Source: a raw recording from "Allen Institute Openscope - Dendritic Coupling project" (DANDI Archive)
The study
The authors image apical dendrites and cell bodies of cortical pyramidal neurons in awake mice viewing Gabor sequences and natural movies, to test whether dendrite-soma coupling depends on how well visual input matches predictions. Patterns are familiar at first and violated in later sessions.

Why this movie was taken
It is one recording of many in that collection, not chosen for its content, so it may be uneventful. Head-fixed female mouse 698808 (Rbp4-Cre;Camk2a-tTA;Ai93, 86 days), free to run on a wheel, anteromedial visual area. GCaMP6f in layer 5 pyramidal neurons brightens when calcium rises. Two planes were imaged together by two-photon: left, nominal 23 µm, aimed at apical dendrites; right, nominal 350 µm, aimed at cell bodies. Contrast is fixed but separate for each panel; a bright cell can ghost at the same spot in the other. Forward movies: 'flower' 0.7-9.7 s, 'worms' 10.7-19.7 s, 'flower' 20.7-29.7 s, 'worms' 30.7-39.7 s, 'Touch of Evil' 40.7-49.7 s, with 1 s blanks between. Mean running speed was 9-47 cm/s to about 10 s, 0 until about 22.5 s, then 19-53 cm/s. 160 frames cover 50.12 s, about 0.31 s each (three raw frames averaged); motion-corrected, denoised, trimmed and shrunk. Scale not recorded; orientation uncertain.

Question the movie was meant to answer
How does calcium activity in the dendritic and somatic planes vary over time, and how, if at all, does it relate between planes and to the movies or running?

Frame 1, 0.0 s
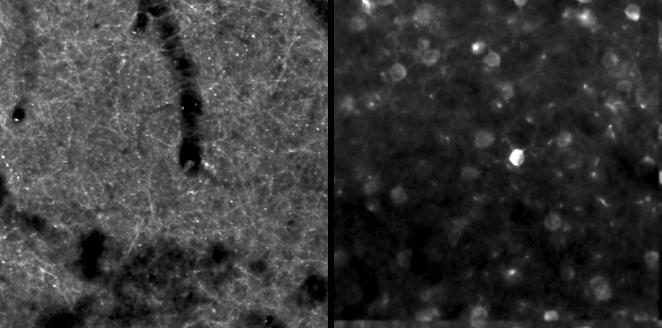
Layer 5 pyramidal neurons join two compartments: a cell body that integrates input and fires spikes, and an apical dendrite that climbs to the cortical surface and branches into a tuft. In other work, tufts receive much feedback and long-range input, and calcium rises there through local dendritic spikes or back-propagating action potentials, while somatic calcium mostly follows spiking. This recording asks how the two levels vary across movies and running. Because tufts spread widely, the fibres in the shallow plane need not belong to the somata filmed below.

At this moment, just before the first movie and with the mouse running, the shallow plane is a dense mesh of fine GCaMP6f-filled processes with bright points, probably varicosities, spines or branches crossing the plane. Blood vessels exclude the indicator and leave dark gaps.

In the deeper plane, most somata are dim, many of them rings because GCaMP6f is largely kept out of the nucleus. Small bright spots among them are probably apical trunks cut in cross-section. One soma far outshines its neighbours, its proximal dendrites visible too; it may be firing, or simply hold more indicator or high resting calcium. Only its change over time can separate these.

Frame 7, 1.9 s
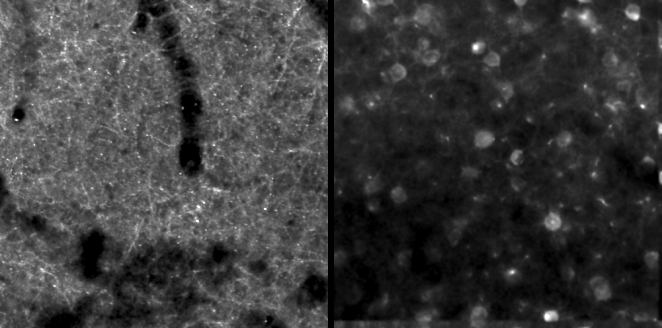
The neurons are active in brief, asynchronous episodes, and the bright soma is one of them: its GCaMP6f signal falls steadily to a dim ring over about 2 s. It had therefore probably just fired a burst, rather than simply holding more indicator. Its neighbour brightens by 0.3 s and then declines, a soma at the deep plane's edge peaks near 0.9 s, and another rises only at 1.9 s.

In the shallow plane, several separate dendritic segments light together at 0.3 s and largely fade by 0.9 s. Their shared timing suggests branches of one tuft, or a few co-active tufts, invaded by a dendritic or back-propagating spike. Other branches follow at 0.6–0.9 s and 1.3 s.

The first tuft event coincides with the neighbour's rise, but one coincidence cannot show they are the same cell. Both precede 'flower' at 0.7 s, so the movie did not trigger them, and no population-wide response follows its onset.

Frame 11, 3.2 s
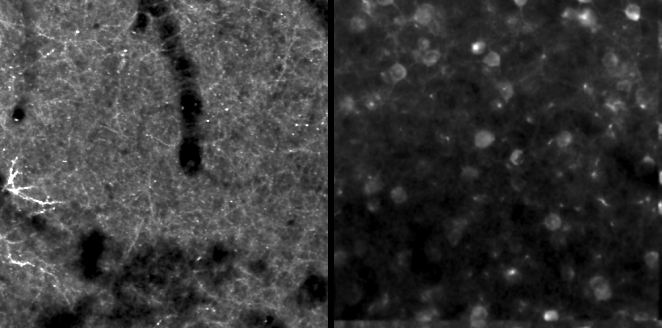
A single apical tuft probably fires a strong dendritic calcium event here, recruiting its branches in stages. One thin branch at the field's edge brightens faintly at 2.5 s. By 2.8 s it and a sister branch are intensely bright, while branches leaving the same junction in another direction stay dim until 3.2 s. A separate segment nearby lights with these later branches, perhaps part of the same tuft.

One spike would cross these branches in milliseconds, so this delay could mean repeated spikes, with early calcium entry confined to some branches and later events invading more. In primary visual cortex, however, only about 3% of layer 5 tuft transients were confined to one imaged branch (PMC6974354), and the mouse is running fast, so branches moving into focus are a serious alternative. Scattered points and short segments across the plane also brighten at 3.2 s, from unknown cells.

No complete soma below flares in step, and the one that rose at 1.9 s has dimmed by 2.5 s. A cell body cut by the deep plane's far edge does rise at 2.8–3.2 s, but it lies a whole field away, so shared input is likelier than a shared cell. The parent soma may lie outside this field. The event falls about 2 s into 'flower', during running, with no general response to either.

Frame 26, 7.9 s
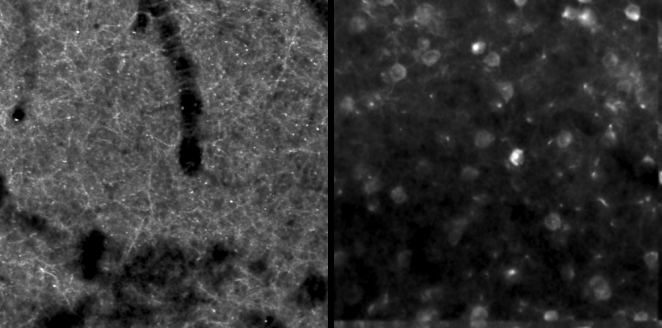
The tuft event ends by about 5.7 s as calcium is pumped out and GCaMP6f unbinds. Its branches part ways first: the long branch is nearly dark by 3.5 s, while a sister and the separate segment are at their strongest. Branches may clear or enter calcium independently, though a slight focal shift during running could also swap them. At 3.8 s, strings of points join into long beaded fibres, probably varicose axons or thin dendrites, mostly dim by 4.7 s.

A tapered pyramidal soma and a set of shallow segments near it then fire together, a plausible soma–tuft pair. At 6.0 s the soma flares with its adjacent process, and in the same step a straight segment, two curved ones and a thin process at the field edge light above; all fade together at 6.3 s and after. The soma's strong flare at 3.8 s had lit these segments only faintly, and a weaker one at 7.2 s leaves them dark, so somatic firing need not invade the tuft fully.

The soma that was brightest at 0 s also fires again, climbing from 3.8 to 4.7 s, dim by 5.7 s and flaring at 7.9 s, with no branches that light each time. Its repeated recovery confirms that its early brightness was activity rather than extra indicator. 'Flower' and running continue throughout.

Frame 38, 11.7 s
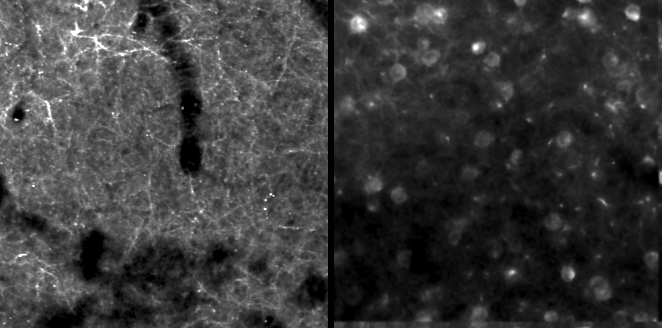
A large apical tuft, or several tufts together, enters a strong calcium event after a few quiet seconds. At 11.0 s the branches are dark; by 11.7 s a branching arbor is lit across to the large vessel, with a separate segment beside the smaller vessel. Unlike the staged event near 3 s, these branches light within one 0.6 s interval, suggesting a widespread dendritic spike or burst invasion. Thin and beaded fibres elsewhere brighten too, so more than one neuron is probably active.

Three somata also brighten between 11.0 and 11.7 s. One lies roughly beneath the arbor, making it a plausible parent, but the other two show that shared input could explain the timing. Its compact shape does not match the arbor, arguing against ghosting.

Earlier, the soma flaring at 7.9 s fades by about 9 s, while a string of points, probably axonal varicosities, lights from 8.5 s. The burst follows 'worms' onset by under 1 s and the end of running by 1–2 s; one occurrence cannot separate these from chance.

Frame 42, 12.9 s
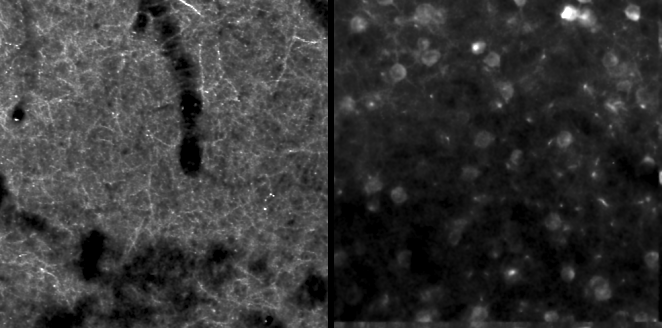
The apical dendrites turn over in two overlapping waves, so the burst near 11.7 s was probably several tufts rather than one. The main branch junction stays bright at 12.0 s but is nearly dark by 12.3 s, while the branch running to the large vessel and the segment beside the small vessel stay lit to 12.6 s. Also by 12.3 s, new segments light at the field edge, along the far side of the large vessel and further beyond. Most have faded by 12.9 s; the edge branch remains clearly lit. With the mouse still, running-related focal shift is a less likely cause.

The somata change over too. The one roughly beneath the first arbor peaks near 12.0 s and fades as the junction darkens. Another, between the edge branch and the far segment, flares at 12.3 s and, like the edge branch, persists. Burst firing that invades the tufts would explain both pairings, but each is a single coincidence and shared input could produce them. They occur within 'worms', with no population-wide rise.

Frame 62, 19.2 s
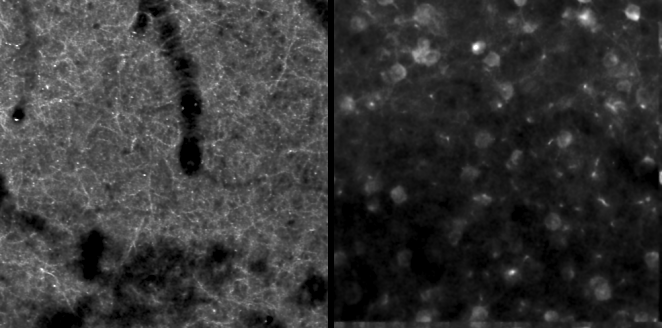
A second, separate tuft fires while the mouse is still and 'worms' runs on, and a dim soma begins a repeated match with a small dendrite. The edge branch is nearly dark by 13.2 s, while its candidate soma takes about a second to decline. At 16.1 s a forked arbor between the two vessels is brightly lit along both arms, barely visible one step before and dark one step after. So brief a signal fits a single dendritic spike or short burst, unlike the prolonged events before it.

Below, a small spot near this arbor brightens only at 16.1 s, at the rim of a large dim soma. It could be the apical trunk of a deeper neuron, which would place the parent soma below this plane, but this is one coincidence.

A short curved segment brightens in three bouts, at 15.1, 15.8 and 17.0 s, each time in step with the same dim cell body. Three matched bouts make a shared neuron plausible, since a chance overlap would have to recur. A cluster of points that has flickered since 8.5 s goes dark after 16.4 s. By 19.2 s a pair of adjoining somata flares without a comparable arbor above, so somatic activity need not appear in the imaged tufts.

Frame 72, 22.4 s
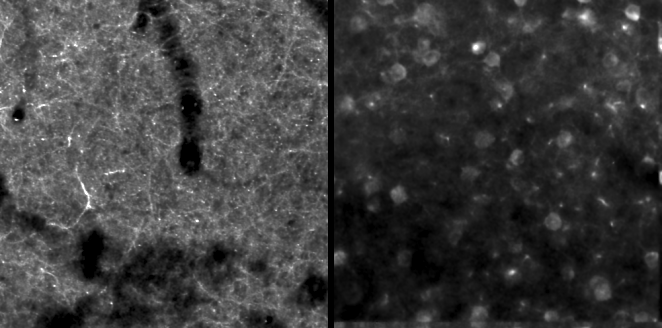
An apical tuft and a soma that may belong to it fire together in the blank between movies. At 19.9 s separate branches below the large vessel begin to light while a soma's apical tip brightens in the deep plane; at 20.2 s both peak, and by 20.8 s both are nearly dark. The soma lies near the arbor but differs in shape and position, arguing against ghosting. A short burst invading the tuft would explain the shared rise and fall. A second, more distant soma also rises at 19.9 s and outlasts the arbor, so shared input remains a real alternative. With the mouse still and no movie on screen, neither a running bout nor an ongoing movie is needed.

'Flower' onset at 20.7 s brings no general response through 21.8 s. At 22.4 s, close to running onset, another branch near the smaller vessel flares with many scattered points, while only a few somata brighten modestly. That branch was already faintly visible at rest, favouring calcium entry over focal shift. The points are probably axonal varicosities or fine dendrites, perhaps recruited by arousal, though one coincidence cannot establish that.

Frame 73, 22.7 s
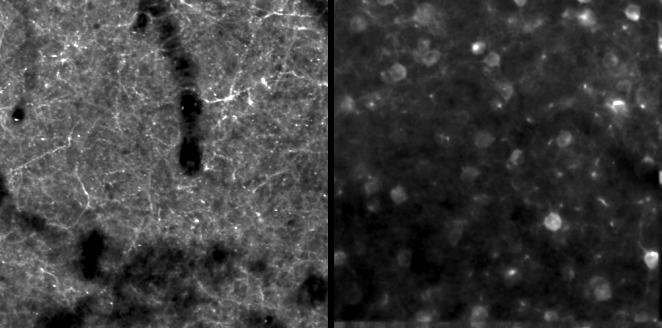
Calcium activity spreads to more apical tufts and a few somata around running onset, making this one of the broadest shallow-plane episodes so far. Within 0.3 s, the branch that flared near the smaller vessel dims while a long process continuing from its far end lights. A new arbor brightens beside the large vessel, and beaded fibres and points light elsewhere. Several cells are probably firing, their tufts perhaps driven by shared long-range or arousal-related input.

Below, three somata brighten sharply, one with a thin process running from it, probably its apical dendrite, as expected if spikes invade it. Another lies close to the new arbor and could be its parent; the other two have no clear arbor above. Neighbouring somata and small processes keep their shape and brightness, arguing against a deep-plane focal shift and against population-wide firing. The timing favours running over 'flower', which began 2 s earlier, but its earlier running onset was not filmed for comparison.

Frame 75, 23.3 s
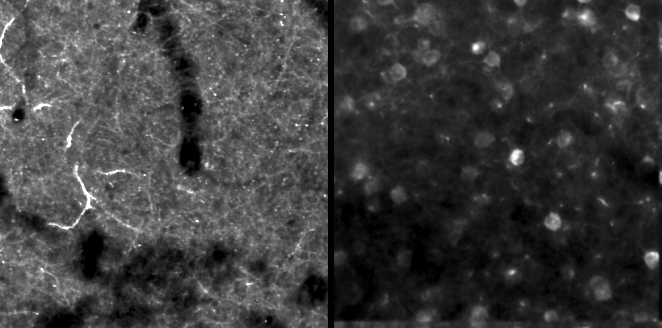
Calcium activity hands over from one set of apical dendrites to another as running begins, rather than rising everywhere. The arbor beside the large vessel fades by 23.0 s and is dark at 23.3 s, while its candidate soma fades mainly in the second step. This keeps their pairing plausible.

Across the large vessel, a forked branch already faint at 22.7 s strengthens at 23.0 s and is intense at 23.3 s, with side branches and separate segments around the smaller vessel. A tuft, or several, is probably firing dendritic spikes or being invaded by bursts. The nearby long process instead peaks at 22.7–23.0 s and fades by 23.3 s, rising and falling with a soma that flared alongside it. It may therefore belong to another cell, though a slight running-related focal shift could also alter which pieces appear.

Below, the soma that was brightest at 0 s flares abruptly at 23.3 s. It fired repeatedly in the first running bout but stayed dim throughout the stop, so its firing may depend on running or arousal. It lies well to the side of the fork; a nearer soma brightens modestly and is a more plausible parent. Most others stay steady or dim, so running is not driving a uniform response. 'Flower' continues.

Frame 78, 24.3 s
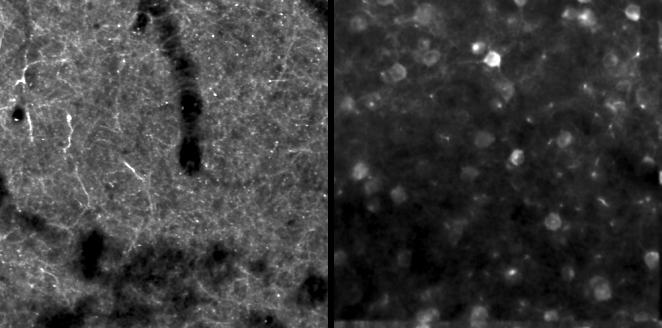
The apical dendrites appear to turn over again, but part of this change is probably movement through focus. The forked branch stays intense until 23.6 s, dims at 24.0 s and is almost dark by 24.3 s. Over the same steps, the long edge branch gives way to a branch point and a thin process beside the smaller vessel, a nearby segment changes outline and lengthens, and a short segment with a fainter continuation lights elsewhere. Such joint replacement suggests that running brings other pieces of still-active tufts into the shallow plane, though separate dendritic events could contribute.

Below, one soma brightens slightly at 24.0 s and sharply at 24.3 s, its fine dendrites becoming clearer, consistent with a spike burst. Its neighbour stays steady, so focal shift is unlikely, and no obvious arbor lights above it. The soma that flared at 23.3 s fades, while one near the forked branch brightens by 23.6 s and outlasts the branch's signal, leaving that pairing plausible but unproven. Running and 'flower' continue without a population-wide response.

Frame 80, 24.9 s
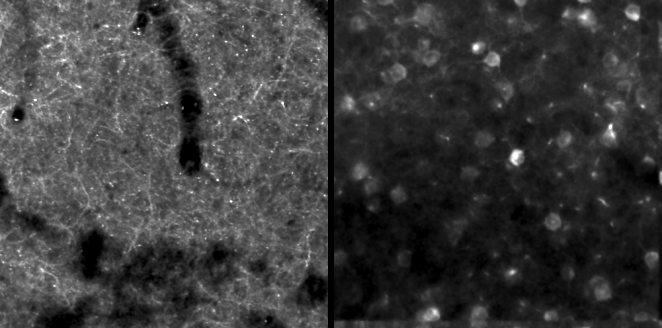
The tapered pyramidal soma and its neighbouring shallow segments fire together again, strengthening the view that they belong to one neuron. At 24.9 s the soma emerges from near background, brightest at its tip, probably the base of its apical dendrite. In the same step the straight segment, the curved ones and the thin edge process that lit with it at 6.0 s all return across the large vessel. A spike burst invading the tuft is the simplest explanation; shared input would have to pick out the same soma and the same branches twice, 19 s apart.

Elsewhere, activity leaves the tufts beside the smaller vessel while running and 'flower' continue. The bright branches there have mostly dimmed by 24.6 s and are nearly lost by 24.9 s. At 24.6 s little replaces them, so falling calcium probably explains this step better than focal shift, though shift may still contribute.

The soma that flared at 23.3 s, already moderately bright, flares again at 24.9 s without an obvious matching arbor. The one that flared at 24.3 s stays bright at 24.6 s, then fades, supporting a burst. Most neighbours barely change, so this remains asynchronous firing.

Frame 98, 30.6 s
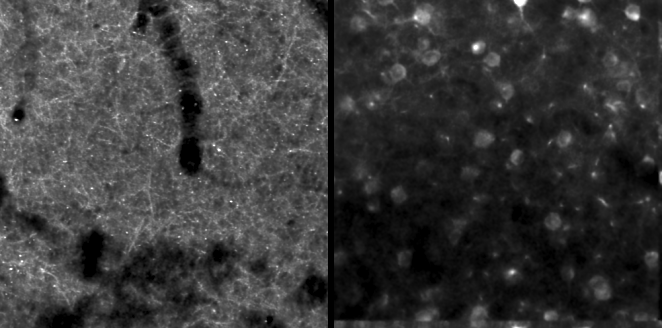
The tapered soma and its segments fire together a third time, after which layer 5 activity thins out while the mouse keeps running, so running does not hold the population active.

At 25.5–25.8 s, a long thin process and several beaded strings, probably a dendrite and fine dendrites or axons, light in the shallow plane. Two somata in the same general region flare with them. All have largely faded by 26.8 s, so one may be the parent, but shared input fits equally.

The tapered soma dims by 26.2 s and flares again at 26.5–26.8 s. The segments seen at 6.0 and 24.9 s return at 26.5 s and fade first, as thin branches would if they clear calcium faster than a cell body. A weaker flare at 29.6 s, mainly at the soma's tip, raises some of them only slightly. Tuft recruitment therefore seems stronger with stronger firing. A row of nearby points also lights at 26.8 s.

From 27.7 to 29.3 s both planes are quiet. By 30.6 s, one soma at the field edge flares with its attached process, another brightens with its dendrites, and only small points light above. This rise precedes or borders 'worms' onset, so a visual response is unlikely.

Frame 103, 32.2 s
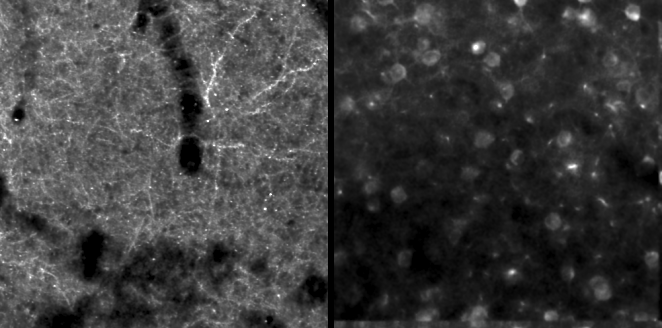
A large apical tuft, or several together, fires a calcium event across many branches while the mouse runs and 'worms' plays. Its branches are unlit through 31.8 s, then light on several sides of the large vessel by 32.2 s. This fits a dendritic spike or back-propagating burst reaching the whole arbor, unlike the staged recruitment near 3 s. Resting fibres and points among the branches stay in place, so focal shift is unlikely.

In the same step, a short, bright process appears in the deep plane roughly beneath the arbor. Too slender for a soma, it is probably an apical trunk crossing obliquely, which would place the parent soma deeper, as suspected at 16.1 s. Shared input remains possible; its shape does not match the branches above, arguing against ghosting.

The somata that flared at 30.6 s fade, and another brightens briefly at 31.8 s. The tuft event comes about 1.5 s after 'worms' onset, comparable to the 11.7 s burst about 1 s after the first onset, but two loose coincidences do not show visual driving.

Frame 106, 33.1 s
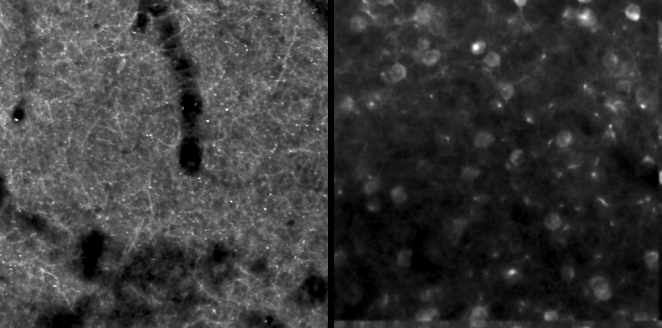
The apical tuft event ends as abruptly as it began. Its branches around the large vessel are only faint traces by 32.5 s and largely merge with the resting mesh by 32.8 s. This fall is close to GCaMP6f's own decay, so calcium entry probably stopped almost at once, as expected after one dendritic spike or short burst. The branches dim together, unlike the tuft near 3–4 s, which supports a single widespread event. Neighbouring fibres and points stay in place, so a focal shift is unlikely.

The short process in the deep plane dims over the same steps, still visible at 32.5 s and almost gone by 32.8 s. This shared rise and fall strengthens the idea that it is the arbor's apical trunk, though shared input could still explain one event.

Most somata barely change, and only a small deep process brightens modestly by 33.1 s, with no arbor above. 'Worms' and running continue, so neither sustained the tuft event.

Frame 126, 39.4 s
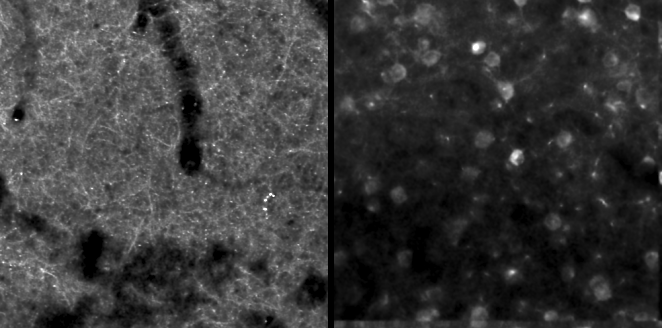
One pyramidal soma fires two bursts, and the same tuft segments light with it both times, among the strongest evidence in this recording for one neuron seen at two levels. At 34.0 s its GCaMP6f signal surges and its proximal dendrites stand out, while several shallow segments light, one curving along the large vessel close to the soma's position. All are near the resting mesh by 34.4 s. At 37.8–38.1 s the soma surges again, and the same segments return more brightly, then go dark by 38.5 s while the soma is still intense. Repeated invasion of the tuft by spike bursts, or dendritic spikes driving them, fits better than chance, and the fibres' shapes differ from the soma's, arguing against ghosting. The soma's slower decay makes the tuft look silent if only a later moment is sampled.

The tapered soma also flares at 36.6 s, again with its own straight and curved segments; a weaker flare at 33.4 s left them dark.

A row of points lights at 33.4–34.4 s and from about 36.6 to 38.5 s, probably varicosities recruited repeatedly. Other events are scattered: somata at 34.4, 35.6 and 35.9 s, an edge process and a distant soma at 37.2 s, then a cluster of points from 38.8 s. 'Worms' and running continue without collective firing.

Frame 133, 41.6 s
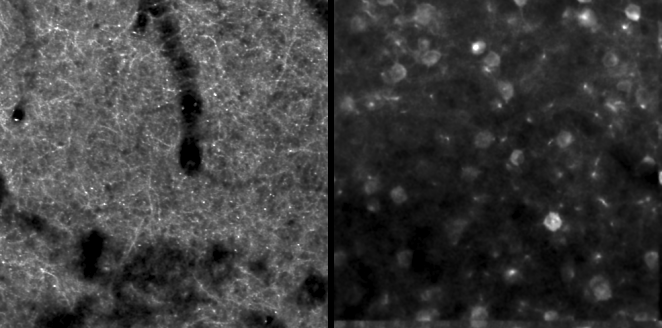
The clustered points and the soma that were bright together at 39.4 s probably belong to different cells. The points, probably varicosities or spines on a short stretch of fibre, begin to light at 38.8 s and peak by 39.1 s, before the soma peaks at 39.4 s; they are nearly gone by 40.3 s, whereas the soma is still declining at 41.0 s. The same cluster was also bright at 8.8–9.8 s and flickered on to 16 s, while this soma stayed silent, so the overlap looks like chance or shared input.

Both planes are then quiet through 'Touch of Evil' onset at 40.7 s. Between 41.0 and 41.3 s, a previously dim soma flares abruptly and stays bright at 41.6 s, probably after a spike burst. No full arbor lights above it. A thin process brightens faintly at 41.3 s along the same line as the long process of 22.7–23.0 s, when this soma also flared; it may be one of the cell's dendrites, although the soma's flares at 1.9 and 5.0 s lit nothing there. Scattered points and fibres follow at 41.6 s, some near the large vessel. The timing could fit a visual response, but most neighbours stay unchanged, and this soma has also fired without a movie onset.

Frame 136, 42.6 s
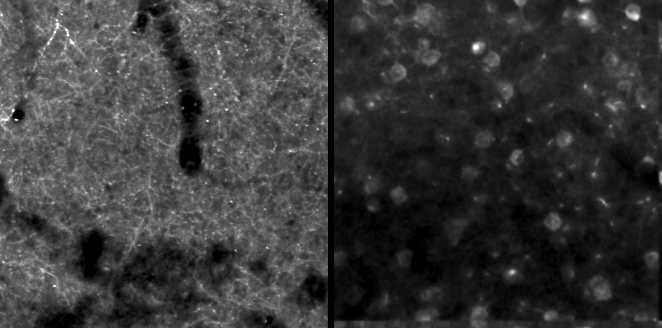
A forked apical dendrite starts a calcium event while the soma that flared at 41.3 s recovers, so this soma and tuft change in opposite directions. The fork is faint at 41.9 s. By 42.2 s both arms are bright and beaded, along with a separate segment beside the smaller vessel, and all stay lit at 42.6 s. Repeated dendritic spikes or a burst invading the tuft could sustain this; the separate segment may be part of the same tuft.

The soma has already dimmed clearly by 41.9 s and continues toward a modest ring, making it an unlikely parent. No other soma flares with the fork, so its parent may lie outside or below this plane. A thin process in the deep plane fades before the fork peaks, which does not support its being the trunk.

Beyond the large vessel, a beaded fibre is recruited at 41.9 s and partly fades. The tuft rises 1–1.5 s into 'Touch of Evil', but most somata stay steady, so a visual cause remains unproven.

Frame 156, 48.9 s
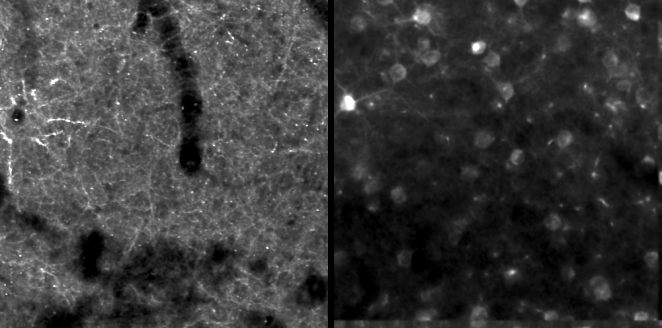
A pyramidal soma fires first and a large apical tuft above it follows, one of the closest spatial pairings in the recording. The soma is already intense at 48.2 s with its dendrites standing out, while the branches above are still dark; they appear faintly at 48.5 s and are bright on several sides of the smaller vessel at 48.9 s. This lag of 0.3–0.6 s suggests that sustained spiking gradually recruited the tuft, rather than a dendritic spike starting the burst, if both belong to one cell. The branches spread far beyond the soma's outline, arguing against ghosting. At 46.3 s the same soma had flared briefly, nearly as brightly, without these branches. Different segments lit then, but another soma flared too, so they cannot be assigned. Prolonged firing, more than peak brightness, may be what reaches the tuft.

Elsewhere the planes often diverge. The earlier fork persists to 43.5 s and is gone by 44.8 s, as another soma and scattered segments light at 43.2–43.5 s. Somata flare at 44.8 and 45.7 s without matching arbors. At 47.0 s a bright soma and a deep oblique process light with long dendritic segments above, and by 47.6–47.9 s other dendrites light without a strong somatic flare. 'Touch of Evil' and running continue, yet firing remains scattered.

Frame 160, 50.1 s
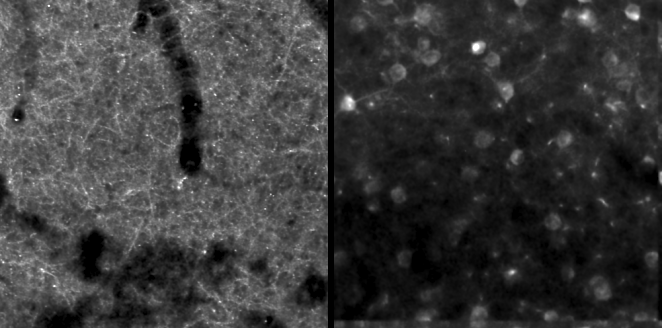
The paired tuft and soma recover at different speeds. The tuft branches around the smaller vessel are still strongly lit at 49.2 s, fall together to traces by 49.5 s and merge with the mesh by 49.8 s. The soma directly below stays intense until 49.8 s and dims clearly only at 50.1 s. Since it also brightened first, its firing brackets the tuft event at both ends. Thin branches probably clear calcium faster than the large cell body, although continued somatic spiking without tuft invasion could also prolong its signal. A shared cell is plausible, but this pairing was seen only once and shared input remains possible.

The soma that was brightest at 0 s flares at 49.2 s and fades by 49.8 s with no new arbor above, while another, already bright at 48.9 s, declines. The tuft signal collapses before 'Touch of Evil' ends at 49.7 s, so the movie's end did not stop it. In the following blank, only a small cluster of points lights beside the large vessel's tip.

Across this recording, at least two somata fire repeatedly with the same shallow segments, so the planes are coupled for some cells, while many other events appear at one level only. No movie onset has a consistent effect. Several somata fire only during running, but with one stop the link is only suggestive.

